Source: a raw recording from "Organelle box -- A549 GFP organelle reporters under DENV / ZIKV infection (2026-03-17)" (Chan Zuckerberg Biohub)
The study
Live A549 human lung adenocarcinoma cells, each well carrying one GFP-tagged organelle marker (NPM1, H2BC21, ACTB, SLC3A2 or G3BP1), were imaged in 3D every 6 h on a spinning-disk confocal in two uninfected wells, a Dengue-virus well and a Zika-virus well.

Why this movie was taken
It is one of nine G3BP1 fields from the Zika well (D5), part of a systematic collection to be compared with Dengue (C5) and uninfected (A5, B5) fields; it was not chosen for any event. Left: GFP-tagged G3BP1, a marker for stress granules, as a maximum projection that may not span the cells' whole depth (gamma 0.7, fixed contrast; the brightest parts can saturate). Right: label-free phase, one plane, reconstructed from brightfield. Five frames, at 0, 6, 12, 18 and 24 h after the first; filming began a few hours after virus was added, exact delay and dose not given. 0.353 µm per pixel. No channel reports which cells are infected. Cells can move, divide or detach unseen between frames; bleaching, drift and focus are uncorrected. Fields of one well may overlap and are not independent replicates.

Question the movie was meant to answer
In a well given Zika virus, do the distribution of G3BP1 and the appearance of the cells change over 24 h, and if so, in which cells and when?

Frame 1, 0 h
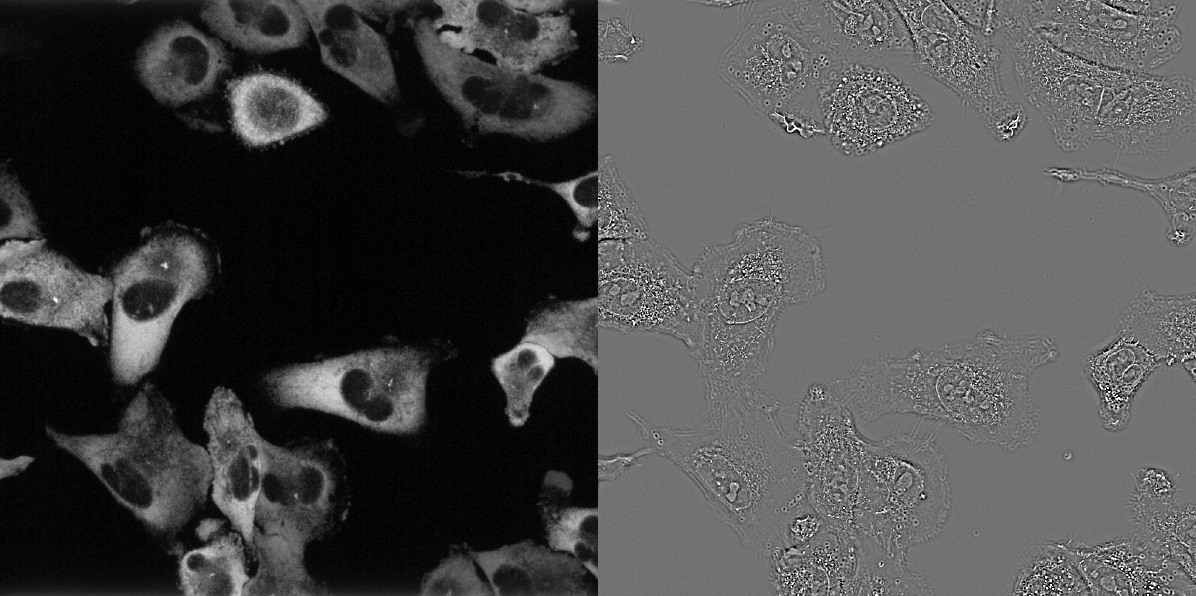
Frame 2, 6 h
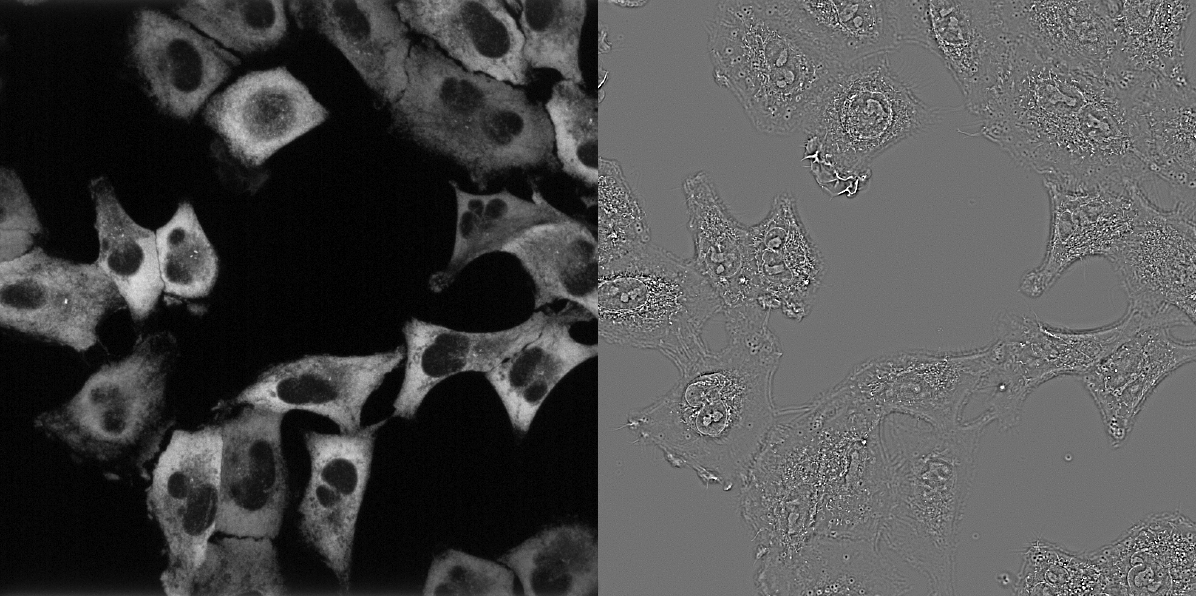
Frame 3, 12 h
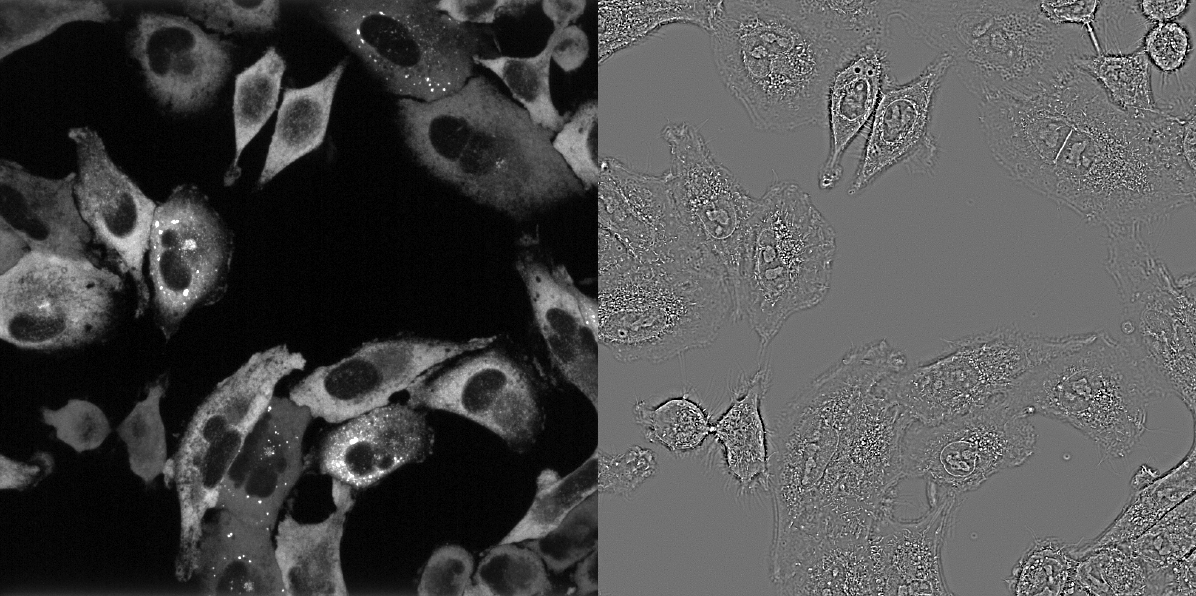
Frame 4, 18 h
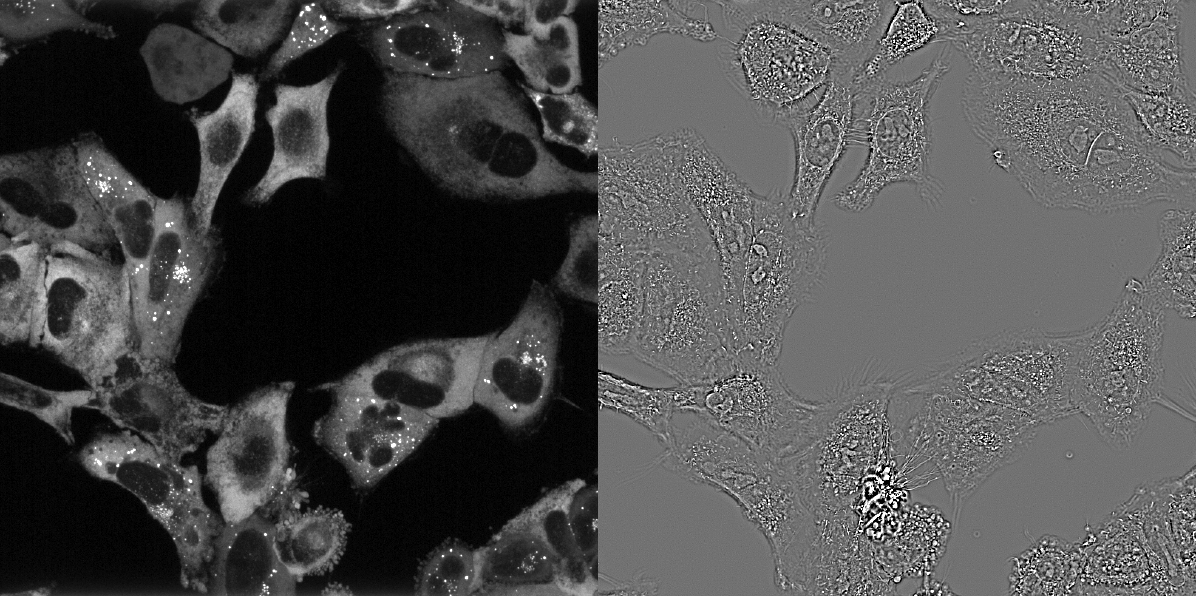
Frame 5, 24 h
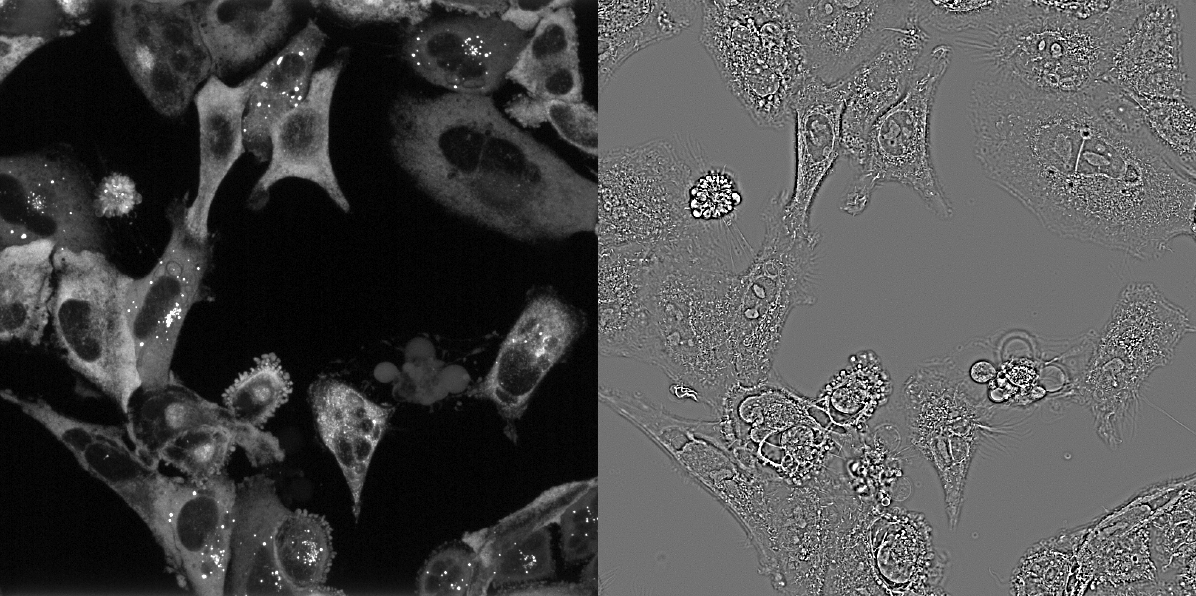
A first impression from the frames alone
Discrete G3BP1 granules and the rounded juxtanuclear G3BP1 mass look like alternative states of a cell. Seen: at 24 h the cells holding a rounded, smooth-edged G3BP1 mass in the hollow of the nucleus have few or no bright discrete granules, while the strongly granular cells (surviving cell of the left pair, top cells) have no such mass. A dim lower-left cell already shows haze in the same place at 18 h. Established: Zika can suppress stress granules, and it reorganises ER near the nucleus and centrosome. Inference: the mass may mark cells where infection has redirected G3BP1 or crowded cytoplasm into a juxtanuclear compartment, while granules may mark cells whose RNA-sensing response was not blocked. If so, the granular cells need not be the most infected ones. Cytoplasm collapsed by contraction is the main alternative, since several mass-bearing cells are blebbing.

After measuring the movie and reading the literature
Smooth perinuclear G3BP1 mass versus granules, Zika well
In a well given Zika virus, none of 11 cells with a smooth lump of the stress-granule protein G3BP1 beside the nucleus also had many bright dots, but when lumpy or textured masses are counted too, 11 of 23 did, so the two look more like overlapping forms than strict alternatives.

The test that speaks against exclusion comes first. I removed granules computationally, shuffled 192 cells and scored masses without seeing the spot counts. Counting any discrete G3BP1 mass beside the nucleus, 11 of 23 mass cells in three Zika fields were granular, against 37 of 88 others: no association (P 0.64). Counting only smooth, rounded masses, 0 of 11 were granular, against 48 of 100 (nominal P 0.002). So the first reader's contrast holds for smooth masses and disappears when textured ones are included. Both counts are biased: the strict one excludes dotted masses by definition, on cells I partly recognised; the broad one can mistake a granule cluster for a mass.

The appearances themselves are real. Granular cells were 12/26, 20/39 and 16/46 in the Zika fields, 6/41 in Dengue and 0/74 in uninfected fields. Smooth masses measured about 11-42 µm², against 0.9-8 µm² for the small spot of uninfected cells; none was scored in 40 sampled uninfected cells.

Time points both ways. A blebbing cell with a haze at 18 h is probably the blebbing cell in the same place with granules at 24 h. But a spread mid-right cell without granules at 6 and 12 h has a mass at 18 h and is dead at 24 h, and the upper-left cell showed no granules before its mass. Those two mass cells were not blebbing, so contraction does not explain every mass. The image is a maximum projection, which can brighten thick cytoplasm or overlay two cells, and free GFP was not filmed; thickness may explain some masses. Three of four in the main movie at 24 h are in contracted or blebbing cells.

My reading, inferred: one juxtanuclear compartment, possibly virus-remodelled ER, in which G3BP1 is diffusely enriched or condensed, with intermediates. Zika builds perinuclear ER compartments, and G3BP1 has been placed at Zika replication complexes in Huh7. An A549 study found no G3BP1 enrichment in replication organelles and granules in 10% of Zika-infected cells. The dots may be RNase L-dependent bodies.

No channel reports infection, so whether granular cells are less infected is untested. The record reports no result. What is new is a small per-cell count, from one well, in need of blinded scoring of all nine fields with dsRNA, NS3, PABPC1 and free GFP.

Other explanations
1. Truly alternative fates, granule formation blocked with G3BP1 redirected versus not blocked (about 15-20%). For: 0 of 11 smooth-mass cells granular against 48 of 100. Against: 11 of 23 broad-mass cells granular, probable conversion, Dengue coexistence, selection for smoothness.
2. Cytoplasm thickened or crowded by contraction, or dying cells (about 20%). A maximum projection adds weight to this: it could brighten a thick juxtanuclear region, and it can also place granules of an overlapping cell onto a mass. For: three of four masses in the main movie at 24 h are in contracted or blebbing cells; the mid-right cell was dead 6 h later. Against: the mid-right (18 h) and upper-left (24 h) mass cells are spread and not blebbing; no smooth mass in 40 sampled uninfected cells, but contracted uninfected cells were few and no free GFP was filmed.
3. Post-mitotic or multinucleate geometry (about 5%): the upper-left cell had GFP through the nuclear area at 18 h and several nuclear lobes around the mass at 24 h; does not explain the mid-right cell.
4. Enlarged version of the small juxtanuclear spot of uninfected cells (about 5%): same location, generally smaller.
Separate caveat: dots may be RNase L-dependent bodies, not canonical stress granules (PMC7008361, PMC10830107).

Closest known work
Nearest: PMC6613768 (opened): Zika in Huh7; few infected cells have granules; G3BP1 in replication-complex fractions and colocalised with dsRNA and envelope. Same: granules scarce, G3BP1 redirected. Differs: fixed cells; no per-cell mass-versus-granule count in the passages read. What is left as new: only a per-cell count in live A549 cells, 0 of 11 smooth-mass cells granular, not independently confirmed.
PMC10830107 (opened): A549; 10% of Zika-infected cells have stress granules at 24 h; G3BP1 not enriched in viral replication organelles. Contradicts a simple G3BP1-at-replication-site reading.
PMC5531678 (opened): Zika in Vero and U2OS GFP-G3BP1; TIAR concentrates perinuclearly with viral RNA and granules are absent. Its discussion cites JEV capsid-Caprin-1 sequestering G3BP1 perinuclearly with impaired granules, close to the proposed idea.
PMC7008361 (opened): RNase L-dependent G3BP1 bodies in A549.
PMC10754076 (opened): live perinuclear Zika ER compartments; no G3BP1 in passages read.
PMC5225315 (opened): cites sporadically oscillating granules in dengue-infected Huh7, favouring transient states.
PMC12282152 (abstract only): arterivirus recruits G3BP1 to replication sites without stress granules.

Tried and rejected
First granule threshold and top-hat mass score: uninfected cells scored granular. Log h-dome mass detector: 13/74 uninfected cells positive, visible masses missed. Ring-contrast detector: 38-65/74 uninfected cells positive; its odds ratios are not used. Core-to-annulus median ratio: inflated by the dark nucleus. Half-maximum area failed for (262,392). Fixed-crop tracking failed for most cells, which move too far in 6 h. Semi-blind score: kept, but only partly blind, and granule clusters survive the opening. Saturated granules prevent intensity comparison. Fate of granule or mass cells not quantified.

